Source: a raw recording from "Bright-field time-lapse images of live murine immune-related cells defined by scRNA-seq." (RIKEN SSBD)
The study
The depositors filmed single live mouse cells, then isolated them with an automated cell picker and profiled them by single-cell RNA sequencing, which gave each cell its type. One set covers three cell lines (T cell, leukemia, hematopoietic progenitor), the other primary blood mononuclear cells (CD4+ T, CD8+ T and B cells).

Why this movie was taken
It is one of many single-cell recordings linking appearance over time to a sequencing-defined type; it was not chosen for any event. This cell was assigned to the leukemia line; the three lines were imaged as a mixture (inferred from the file name). No treatment, stimulus or control is recorded; medium, temperature and substrate are unknown. Greyscale bright field, Nikon Ti2-E, 20x objective, one focal plane, no fluorescent marker: brightness is optical contrast and depends on focus. 30 frames, 1 min apart, 0 to 29 min. The 32 x 32 µm crop (100 x 100 px enlarged 4x, 0.08 µm per pixel as shown) appears re-centred on the cell in each frame (inferred), so travel across the dish cannot be read. Contrast is fixed; no frames were dropped or averaged.

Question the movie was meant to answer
The record states none for this movie; it can be asked whether, and how, the cell's outline, shape and internal texture change over 29 min.

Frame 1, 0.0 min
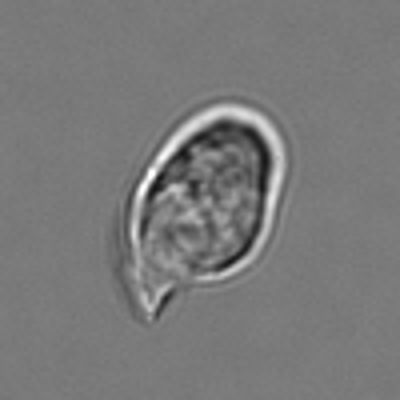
This is a single mouse leukemia-line cell, a blood-lineage cell that in culture typically sits loosely on the substrate. Its shape is set by the actomyosin cortex beneath the plasma membrane: cortical tension pulls the cell toward a sphere, while local actin polymerisation, adhesion or weakening of the cortex lets the surface extend. In leukocytes generally, rear contraction and front protrusion together produce a polarised, crawling shape. The recording applies no known stimulus, so it asks how much this cell reshapes spontaneously over half an hour, information the depositors could pair with its transcriptome.

At the start the cell is already polarised rather than round. Its body is an ovoid roughly 10 µm wide and about 14 µm long, drawn out at one end into a short, pointed process with a thin, low-contrast margin beside it. That process could be an adherent tail (uropod-like) or a protrusion; one frame cannot tell which, and re-centring hides the direction of travel. The smooth, continuous edge elsewhere, with no blebs, suggests an intact membrane under tension. The mottled interior probably combines nucleus and organelles, but without a label or a clear nuclear boundary I cannot separate them. Nothing indicates division or death.

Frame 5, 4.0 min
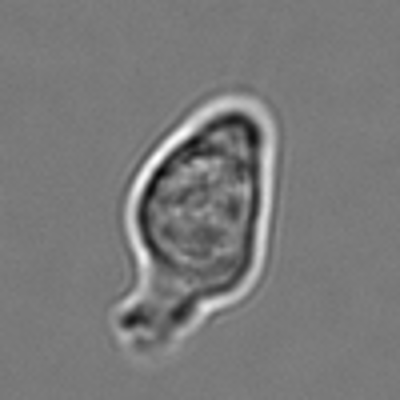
The cell is crawling, or at least travelling, with the process end leading. Measured against the faint fixed pattern of the background, which slides through the re-centred crop, it advances about 23 µm in 4 min, 5-7 µm each minute, along its long axis; drift of the medium could add to this. Its shape changes as it goes. At 1 min the end opposite the process is a smooth, blunt lobe behind a shallow waist. The cell is pear-shaped at 2 min, a rod about 20 µm long at 3 min, and now tapered at the lobe end. The lobe's tip moves forward at every step, so the lobe is probably the trailing rear being drawn along, not a protrusion pushed backward.

The process changes just as fast, from a point to a small out-of-focus knob at 2 min, then to a broad neck with a lobed, ruffled end. At the leading pole this fits a ruffling, actin-driven front rather than a uropod, which migrating T cells carry at the rear (PMC2808253). Its blur suggests that it partly leaves the focal plane.

A rounded compartment about 9 µm across, probably the nucleus, now fills the body but not the neck, so the process would be mainly cytoplasm.

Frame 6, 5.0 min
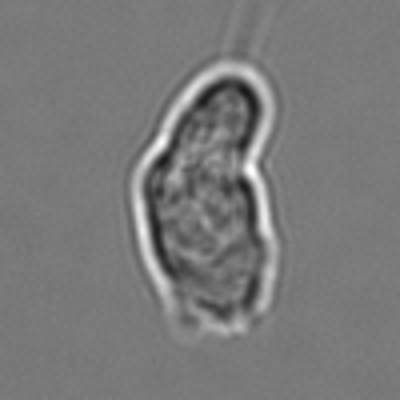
The cell makes its longest advance so far, about 9 µm in a minute, and stretches a rounded rear lobe behind it. The tapered end of a minute ago is now a lobe 6-7 µm wide, set off by a sharp waist notched on both flanks. The lobe's tip has itself moved forward by nearly 9 µm, so the lobe was not pushed out backward; the body probably moves ahead while a stiffer or contracting collar of cortex narrows behind it. A waist also appeared at 1 min and was lost, so this looks like repeated shape change rather than the start of division.

Granular contents continue through the waist into the lobe, and the rounded compartment has lost its clear upper border. The nucleus may be deforming, or its edge may have shifted out of focus.

At the leading pole the narrow neck has gone. The body now runs into a broad end with a thin, ragged margin, as expected where a ruffling front is filled with cytoplasm and respread. Faint parallel lines beyond the rear lobe could be a tether the cell trails, or a neighbour's process.

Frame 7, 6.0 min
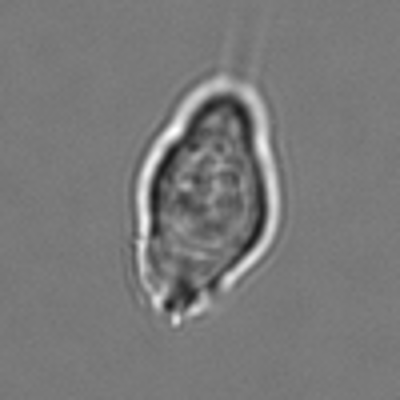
The cell draws its trailing lobe up into the body, so the waist did not tighten. The rear tip moves forward about 4 µm and the front only about 2 µm. One flank notch has smoothed out, the other remains as a shallow shoulder, and the cell has shortened from roughly 20 to 18 µm, including the margin at its leading end, while its body stays broad. Rear contraction or evening of tension along the cortex would do this, and it makes the start of cytokinesis still less likely.

The leading end has narrowed from its broad, ragged margin to a taper ending in a compact, dense knot with a tiny spike. Local contraction could have gathered the membrane there, or a ruffle may have folded up out of focus.

The rounded compartment again shows a curved border on the side toward the knot, so its fading at 5 min was reversible, through deformation or focus.

The faint paired lines still meet the lobe tip, where the edge is now slightly cornered. This favours an attached tether trailing from the rear, though a neighbour's process remains possible.

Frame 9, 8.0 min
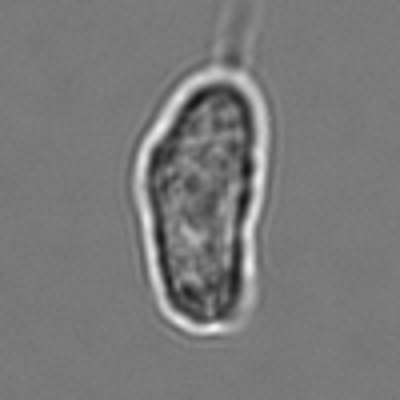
The cell keeps shuttling volume along its long axis. At 7 min it extends the lobe again, about 6 µm wide, from a 9 µm body with a sharp shoulder on one flank. By 8 min that waist has opened out and the cell is a rod about 19 µm long and 8 µm wide. The shallow indentation now lies on the other flank, toward the opposite pole, so contraction probably shifts around the cortex, though passive relaxation could contribute.

The opposite pole has lost its dense knot. At 7 min it spread into a smooth, thin, rounded margin, then became a thicker, blunt end. Such quick spreading fits a protrusive pole better than a fixed uropod. The rounded compartment's border is again untraceable, through deformation or focus.

The paired lines at the lobe tip now look like the edges of one band, 2-3 µm wide with a dark spot at its base. That is broad for a retraction fibre, which weakens my tether reading; it may be a neighbour's process or this cell's own out-of-focus extension.

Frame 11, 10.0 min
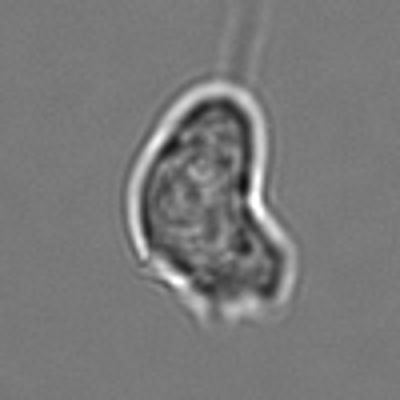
The cell spreads a thin front, then loses it and bends. By 9 min its leading pole has laid out a thin, wrinkled sheet about 4-5 µm beyond the thick body, without granules or the strong edge contrast of a thick margin. The whole cell advances nearly 6 µm in that minute and the sheet's edge gains as much ground, so the sheet was extended forward rather than left behind by a shrinking body. It resembles a lamellipodium; neutrophil-like cells crawl with such actin-filled sheets, often free of the surface (PMC5614560).

By 10 min most of the sheet has gone, leaving a ragged, partly blurred margin, and the whole cell, rear included, has slipped back nearly 6 µm. Loss of grip at the front could let a rear tether recoil, although a passive push from the medium would look the same. A thick, granule-filled lobe has swelled on the neighbouring flank, bending the cell at a sharp notch, probably as cytoplasm entered a weaker sector.

The smooth rear lobe, narrow at 9 min, has broadened again. The paired lines fade to a bare trace at 9 min and return clearly, without the dark basal spot, so focus probably governs much of their visibility.

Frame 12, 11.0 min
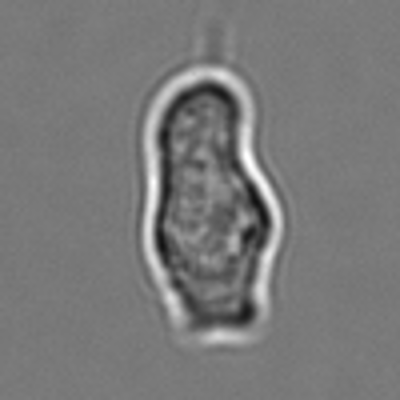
The cell has straightened out of its bend, stretched and regained the ground it lost, advancing between 5 and 6 µm. It lengthens from about 19 to 22 µm including its edge halo, because its front gains about 7 µm while the rear lobe follows by only about 4 µm. The swollen flank sector probably shared its cytoplasm back along the long axis. The sharp notch has opened into a shallow waist that now sits nearer the smooth lobe, while the flank bulge is a low shoulder at mid-body. A constriction can shift this way when cytoplasm flows past it toward a front, although separate contractions at two sites would look the same.

The leading pole has exchanged its ragged margin for a blunt, nearly square end, thick enough to carry a strong edge, so the folded sheet was probably reabsorbed or filled.

The faint band has shortened and changed angle, yet stays centred on the lobe tip although the cell has travelled well over 10 µm since 4 min. A stationary neighbour's process would not keep that position, so a tail or tether belonging to this cell is more likely, with focus explaining its fading.

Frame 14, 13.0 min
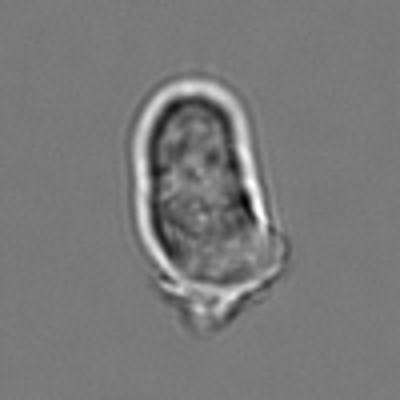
The cell lunges forward on a filled front, then stops and flattens that front into thin membrane again. At 12 min its leading pole is a thick, smooth wedge packed with granules, and the cell, still about 22 µm long, has moved ahead by about 7 µm, rear lobe included. By 13 min it has almost stopped, moving less than 1 µm; the thick body has drawn back to roughly 16 µm, with a thin, rounded sheet on one flank and a folded, ruffle-like point about 4 µm long at the end.

Actin-driven spreading and folding probably make these margins, so a sheet at 9 min, filling by 11-12 min and a sheet again fit a repeatedly protruding front. However, the new membrane reaches no farther than the earlier wedge while the body has withdrawn, so some of it may simply have been left behind.

The waist has opened and the smooth lobe has merged into the body, again without any tightening toward division. The faint band is reduced to a trace at the lobe tip, by defocus or thinning. The lobe trails in the advance at 12 min, as expected of a rear.

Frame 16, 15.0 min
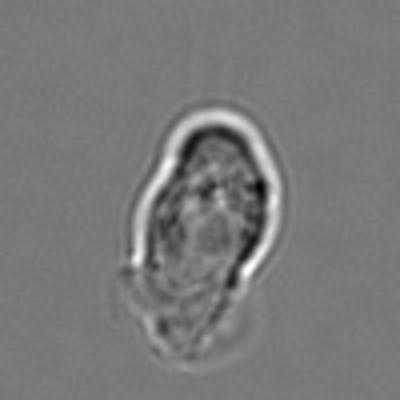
The cell goes through another squeeze-and-spread cycle without gaining ground: it moves ahead about 2 µm by 14 min and slips back 3-4 µm by 15 min. At 14 min the body has rounded to about 11 µm wide, with the rear lobe set off by a waist, while the leading pole folds into a dense ridge. The lobe looks paler and less granular than the body, whose contents end in a curved border at the waist. The lobe's tip has not moved rearward, so the body narrows in front of it rather than pushing it out. The nucleus is probably too large or stiff to enter the lobe with the cytoplasm, although focus could sharpen that border.

By 15 min the lobe has broadened and partly merged back, leaving a shoulder on one flank. The leading pole has unfolded into a thin, smooth-edged fan about 12 µm wide, with a granular cytoplasmic wedge inside. The fan is wider than the roughly 9 µm pole it replaced, so simple retraction of the body cannot explain it. Its tip lies no farther forward than before, however, so this is sideways spreading, probably driven by actin polymerisation, with unfolding of stored membrane as an alternative. Such a front may be poorly attached while the cell slips back.

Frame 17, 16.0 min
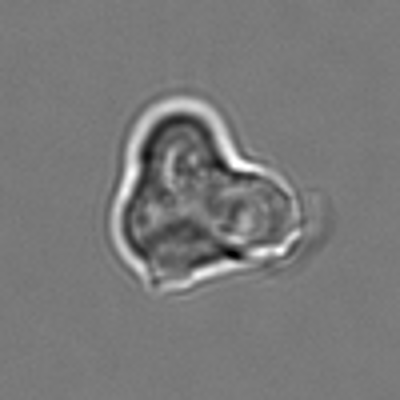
The cell has turned its protrusive activity sideways, trading its single long axis for a three-cornered shape. Within a minute the fan opposite the smooth lobe has collapsed, and the cell has shortened from about 20 to 15 µm. Meanwhile a thick, granular lobe about 7 µm wide has swelled from one flank, behind a sharp notch. Cytoplasm probably flowed from the contracting pole into this sector, repeating on a larger scale the collapse and side swelling at 10 min.

The new lobe carries a faint veil 2-3 µm beyond its tip, so thin protrusive membrane probably now forms here, or part of the fan has swung round. The former fan edge is thick and almost straight between the lobe and a small pointed corner, suggesting membrane under tension, perhaps held by adhesion at the corner.

A rounded, curved-bordered region occupies the side lobe and another curved line lies in the smooth lobe. The nucleus may be deforming between them, though organelles or focus could produce these borders.

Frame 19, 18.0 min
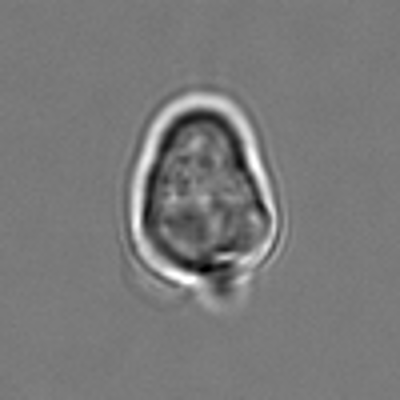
The cell abandons its sideways turn and takes a full crawling stroke along a slightly tilted axis: the front reaches out, then the rear is pulled up. By 17 min the side lobe and the former fan edge have merged into one broad protrusion, and the cell has stretched from about 15 to 22 µm, nearly all of it by forward extension. The three-cornered shape at 16 min was therefore a brief swing of the protrusive sector, not a lasting second front. The outer third is pale and weakly edged with a ruffled margin, while most coarse granules stay nearer the smooth lobe. This suggests a flattened, actin-rich front that excludes organelles.

By 18 min the cell has shortened to a broad pear, about 15 µm long and 11-12 µm wide. Its rear lobe has come forward about 8 µm and its body about 7 µm, while the leading edge gains about 3 µm, so cytoplasm was carried into the new front rather than pulled back from it. Actomyosin contraction at the rear is the probable cause. The sheet is gone, leaving a blurred knob 3-4 µm wide and a faint adjacent veil, probably folded upward out of focus. The knob resembles the one at 2 min, so that early process was probably a collapsed ruffle too, although a small bleb remains possible.

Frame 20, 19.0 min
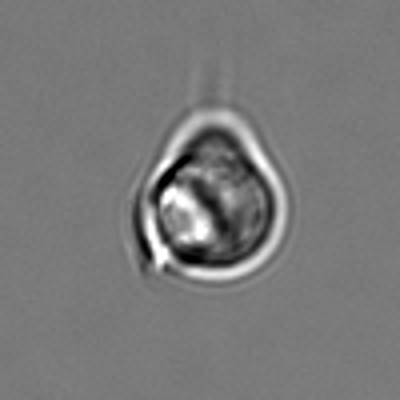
The cell keeps contracting from the rear and moves its surface folding to one flank. It shortens from about 15 to 13-14 µm, becoming a compact drop tapered at the smooth lobe, whose tip comes forward about 4 µm while the front gains only about 1 µm. Its outline shrinks by nearly a fifth, the smallest so far, so the cell has probably become thicker. The leading pole rounds off and loses its knob and veil. A narrow crescent with a spiky end now lies along the neighbouring flank, probably a collapsed sheet folded against the body or a new ruffle starting there.

Just inside that flank, a strongly refracting patch about 4 µm across, bordered by an oblique dark bar, has appeared within a minute. A membrane fold or bulge above or below the focal plane could act as a lens here; a large vacuole, perhaps a macropinosome, is also possible. The bar's sudden appearance beside this patch argues against a metaphase plate.

The paired lines, only traces since 12 min, are again clear and centred on the tapered lobe tip, so their fading was more likely defocus than detachment. This strengthens a tail attached to the rear, but does not prove it.

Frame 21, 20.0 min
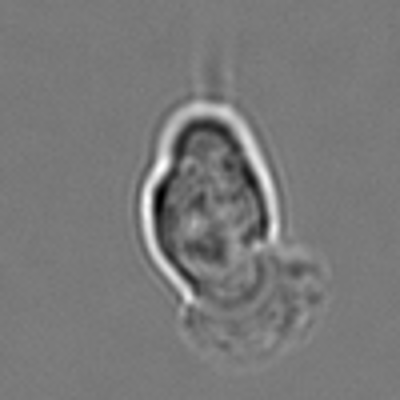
The cell has switched from contraction to its clearest spreading so far, throwing out a thin, ruffled fan about 12 µm wide and 5 µm long from the pole that was smooth and rounded a minute ago. The fan's edge gains ground even though the body has slipped back about 3 µm, so the membrane was extended, not left behind. Actin polymerisation probably drives this lamellipodium-like sheet. The strong cell edge stops at both corners of the fan, as expected where thick cytoplasm thins into a flat margin, and the body's contents end in a curved border at its base, so the bulkier organelles, perhaps including the nucleus, stay behind. Its wrinkled texture argues against a smooth, fluid-filled bleb.

The fan points away from the flank that held the crescent, which has vanished. That crescent was therefore more likely a collapsing fold than the start of this front. The refracting patch and dark bar have gone too, favouring a transient fold or bulge over a lasting vacuole.

The smooth lobe has broadened again behind a shoulder on one flank, with the paired lines still centred on its tip opposite the fan. The cell has by now travelled more than 50 µm in the fan's general direction, with this lobe trailing.

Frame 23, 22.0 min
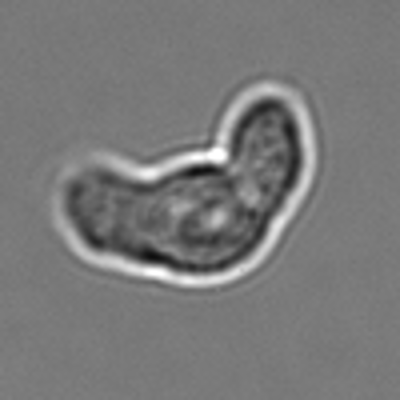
The cell splits its front in two, backs one branch and turns into it. By 21 min the thin fan has collapsed to a ragged fringe, while thick lobes swell on both sides of its base: a rounded bulge on one flank and a blunt arm on the other. Cytoplasm was probably squeezed into these two weaker cortical sectors as the fan lost adhesion or folded.

By 22 min the bulge has been absorbed into a smooth, convex outer flank, and the arm now reaches about 12 µm from the notch. The blurred rim at its tip may be a new ruffle. The whole cell moves about 11 µm toward the arm in that minute, its largest step so far, and swings its heading by about 50°. Competition between the two lobes would explain this; in neutrophil-like cells with split fronts, stretching of the cell weakens both until one retracts (PMC10150694).

The smooth lobe persists as the rear, now roughly perpendicular to the arm. A curved-bordered region, possibly the nucleus, lies at the bend. The notch is deep on only one side, so this is bending, not cytokinesis. The paired lines have disappeared; the tail may have been lost, retracted or carried out of focus in the turn.

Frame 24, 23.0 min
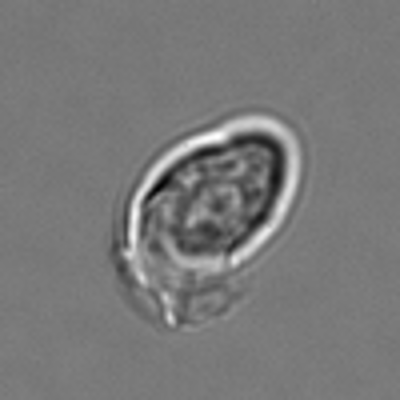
The cell pulls its rear up into the arm and restarts a thin front, so the turn begun at 22 min is carried through. It advances another 5 µm or so on the new heading and draws in to a compact ovoid about 14 µm long. The flank of the ovoid now lies about where the arm's tip was a minute ago, while the rear lobe has come forward, so the arm was filled by the body rather than withdrawn. Actomyosin contraction at the rear is the probable cause. Of the lobe's deep notch only a slight shoulder remains.

Roughly opposite the lobe, a wrinkled sheet about 11 µm wide now extends 4-5 µm beyond the thick body. A sharp ridge crosses it, with a thin veil outside, probably where membrane has folded or two sheets overlap. The sheet's outer edge lies on ground the cell had not covered at 22 min, so active spreading, probably by actin polymerisation, is more likely than membrane left behind.

The granular contents again end in a curved border at the sheet's base, as at 20 min, supporting an organelle-poor, lamellipodium-like front. The lobe tip still shows no paired lines.

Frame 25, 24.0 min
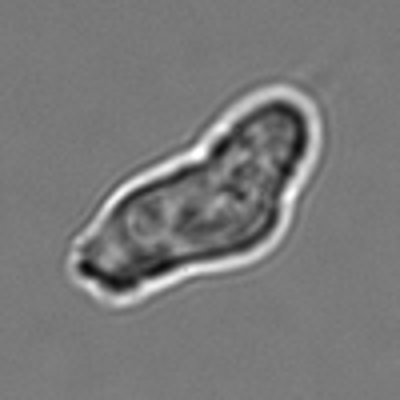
The cell has turned its spread front into a thick arm and stretched along its long axis, from about 18 µm including the sheet to 22-23 µm, by extending forward on its new heading. The front gains 7-8 µm and the rear lobe only about 2 µm. The wrinkled sheet is gone. From the flank that carried its ridge, a granule-filled arm now ends in a blunt, strongly edged tip about 6 µm wide, while the sheet's other side has been withdrawn. Cytoplasm probably flowed into one sector as the rest retracted, repeating the filling seen by 11-12 min. The curved border at the sheet's base has vanished, so organelles appear to have followed; a rounded structure about 3 µm across lies in the arm, too small to be the whole nucleus.

At the rear, the smooth lobe is again set off by a waist indenting both flanks. Because the lobe's tip has not moved backward, the waist probably forms as the body flows ahead of it, perhaps helped by cortical contraction; it stays broad and gives no sign of cytokinesis. Faint paired lines return at the lobe tip, now aligned with the turned axis. A stationary neighbour's process would not follow the cell in this way.

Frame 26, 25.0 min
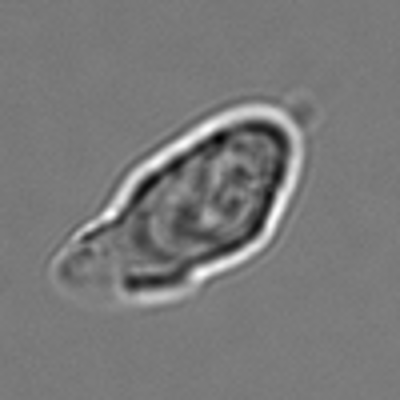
The cell makes one of its longest strides, about 10 µm in a minute, front and rear together, while thinning its thick arm into a sheet. The blunt, strongly edged tip is now a low-contrast, rounded margin about 6 µm wide, reaching 5-6 µm beyond the thick edge on one flank. Overall length stays near 23 µm because the rear lobe came forward as far as the front did. The sheet lies on newly covered ground, so it was extended ahead of the body, probably by actin-driven spreading, and is not membrane left behind by withdrawing contents.

The waist has opened and the smooth lobe has merged into an egg-shaped body, again ruling against progressive constriction. A curved border now lies near the sheet's base, outlining a rounded compartment roughly 9 µm across, probably the nucleus carried forward with the body, though focus may contribute.

A faint, blurred knob 2-3 µm across now sits at the lobe tip, where the paired lines were. Having kept its place through so long a stride, it is more likely a small tail on the retracting rear than part of a stationary neighbour.

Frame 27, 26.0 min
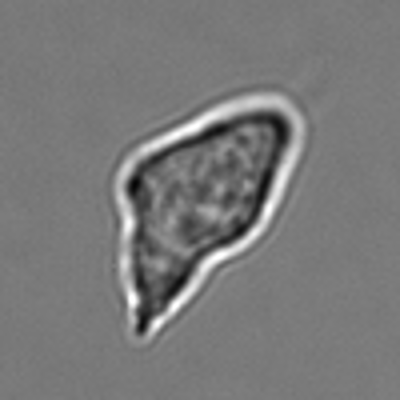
The cell swaps its thin sheet for a tapered, granule-bearing wedge that points in a new direction and ends in a dense point 1-2 µm wide. It remains about 22 µm long and its body advances only about 2 µm, but a strong edge now runs around the whole outline, so little flat margin remains. The point lies about 6 µm beyond the flank that kept a thick edge at 25 min, on ground not covered before. The wedge is therefore a new extension of that flank while the sheet beside it was lost; cytoplasm probably filled it as actomyosin contraction drew in the sheet. The long axis swings that way.

The flank that carried the sheet is now nearly straight between a new blunt corner and the tip. As at 16 min, this suggests cortex under tension, perhaps held by adhesion at the point. A curved border still separates the wedge from the body, so the probable nucleus has stayed behind while granular cytoplasm entered.

The knob at the lobe tip has gone and the faint paired lines are back, so it was probably a transient or focus-dependent view of that structure rather than a stable knob-like tail.

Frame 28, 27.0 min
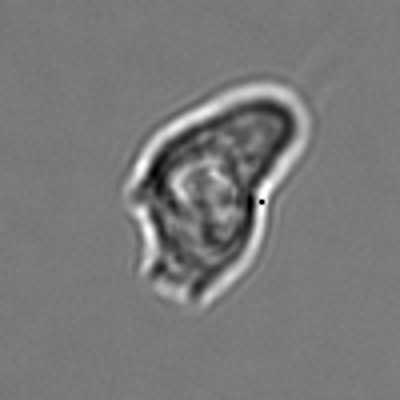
The cell contracts its tapered front and pauses, moving less than 1 µm while it shortens from about 23 to 20 µm including the edge halo. Both ends draw inward by roughly 2 µm, so the rear lobe stands out because the body narrows behind a notch, not because it is pushed backward. The dense point is gone. In its place is a blunt, ragged end about 4 µm wide whose strong edge is interrupted, so the folded tip has probably been drawn in and partly reopened as thin membrane, as in earlier cycles.

The flank that was nearly straight at 26 min now curves inward between this end and the former blunt corner, which has become a small, faint spike. An inward-curving edge between two projecting points fits contractile cortex held at adhesions, strengthening that idea, although two neighbouring ruffles could leave the same hollow.

On the opposite flank, a notch separates the paler lobe from the body. A sharper curved border now outlines the lobe-facing side of a rounded compartment, probably the nucleus held on the front side of the notch, though focus may contribute. The faint paired lines remain beyond the lobe tip.

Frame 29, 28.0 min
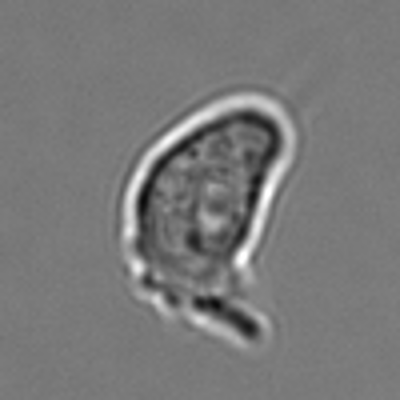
The cell reopens its front as a thin sheet and throws the sheet's edge into a thick ruffle. A low-contrast zone about 3 µm deep now separates the body from a dense, broken ridge roughly 11 µm long. One end of the ridge is a bar 5-6 µm long that overhangs the body's flank. Actin-driven spreading followed by folding or lifting of the edge would explain this within a minute. A finger-like protrusion is also possible, and a passing fragment less likely, since the ridge nearly spans the front.

The body has meanwhile gathered into a smooth ovoid. The hollow flank has filled to a convex curve and its spike is gone, so any adhesions there were short-lived, and two neighbouring ruffles now seem at least as likely.

The lobe's notch has eased to a shallow waist. The sharp border of the probable nucleus has dissolved into finer texture, through relaxation or focus. The paired lines remain faintly visible beyond the lobe.

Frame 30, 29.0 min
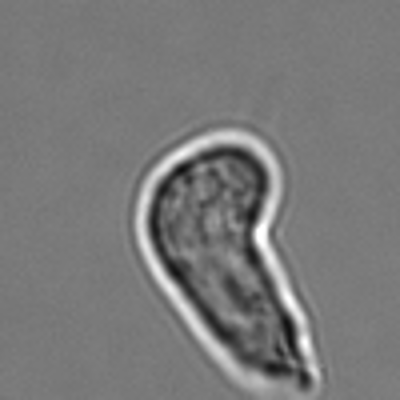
The cell lunges forward about 9 µm as it fills its thin front with cytoplasm, turning toward the flank that the thick ruffle overhung a minute ago. The low-contrast sheet and most of the dense ridge are gone. In their place is a granule-bearing arm about 8 µm wide, strongly edged along both flanks and ending in a blunt tip about 6 µm wide with a dense point at one corner. Fine lines just inside that corner are probably remnants of the folded membrane, so the bar at 28 min was more likely part of the cell's own ruffle than a passing fragment.

The cell lengthens from about 20 to 22 µm because its front gains about 12 µm and its rear lobe about 8 µm, with a sharp notch between arm and rounded lobe on the inner flank only. Cortical contraction there could help drive cytoplasm forward, but this is bending, not cytokinesis. The probable nucleus has no traceable border, and the paired lines are barely detectable.

The recording ends with the cell still cycling between spreading, filling and contraction. It now lies about 85 µm from where it started, the smooth lobe trailing throughout, so this is net travel rather than shape change on the spot, though drift of the medium may have contributed.

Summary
This leukemia-line cell behaves like a polarised, amoeboid leukocyte on the move. Measured against the fixed background pattern that slides through the re-centred crop, it ends about 85 µm from its start, roughly 3 µm/min net, in irregular strides of up to 10-11 µm/min. The small pointed process at 0 min, which I first took for a possible uropod, lies at the leading pole; the smooth lobe opposite it trails throughout. Thin, organelle-poor margins form at the front at 9, 13, 15, 17, 20, 23, 25 and 28 min, probably by actin polymerisation. They then collapse into ridges or knobs, or give way to granule-filled arms (11-12, 24, 29 min). Often the rear is then drawn forward, probably by actomyosin contraction: the cell stretches to about 22 µm at 17 min and shortens to a compact drop 13-14 µm long by 19 min as the lobe catches up. In a few minutes (7, 10, 15, 20-21 min) the whole cell slips back 3-6 µm. When a sheet collapses, cytoplasm sometimes swells sideways and bends the cell (10, 16, 21-22 min); the last of these becomes a real turn of about 50°. Waists reopen each time, so nothing suggests division, and no sign of death appears.

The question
The movie answers this well for outline and shape, which change repeatedly and reversibly: compare the ovoid at 0 min, the bend at 10 min, the pear at 18 min, the waisted rod at 24 min and the bent arm at 29 min. These changes go with travel: in 20 of the 26 one-minute steps longer than 2 µm, the cell moves within 45° of the line from its lobe to its front. Sheets at 9, 20, 23 and 25 min reach new ground and best support active spreading; the one at 13 min does not and may partly be membrane left behind. Forces are not reported, so the roles of actin and myosin are inferred. Internal texture also changes, as granules enter or leave the protrusions and curved borders come and go, but one unlabelled focal plane cannot separate nuclear deformation from focus. Drift of the medium could contribute to the travel, since a rounded T-line cell from the same plate also shifts, but drift would not explain why this cell's heading follows its own front. One cell cannot show what is typical: of the other leukemia-line cells looked at, one polarised cell travels about as far, while two rounded ones stay within a few micrometres.

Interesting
1. Sideways swelling follows sheet collapse at 10, 16 and 21 min, but only the last produces a lasting turn. Lost adhesion or a local drop in protrusion may redirect cytoplasm into weaker cortex, and a branch may steer the cell only when the rear is pulled into it, as at 22-23 min. I am fairly confident of the sequence, but not of the cause. Image F-actin and myosin together, then inhibit Arp2/3 or myosin II.

2. A curved border recurs at waists or sheet bases (14, 20, 23, 25, 27 min). The nucleus may resist entering narrow regions and set where cytoplasm can flow. My confidence is low to moderate. A live nuclear dye with z-stacks would test this, as would altering lamin A/C levels.

3. Faint paired lines beyond the smooth lobe appear from about 4-5 min, fade at 21-23 min and return, staying on the lobe tip over about 50 µm of travel and swinging with its axis (10, 24 min). A stationary neighbour's process cannot do that, so I am fairly confident that they belong to this cell, as a rear tail or membrane trail partly out of focus. Whether the tail pulls the cell back in the slipping minutes is a guess. Membrane labelling, z-stacks, faster frames and uncropped fields would test this.

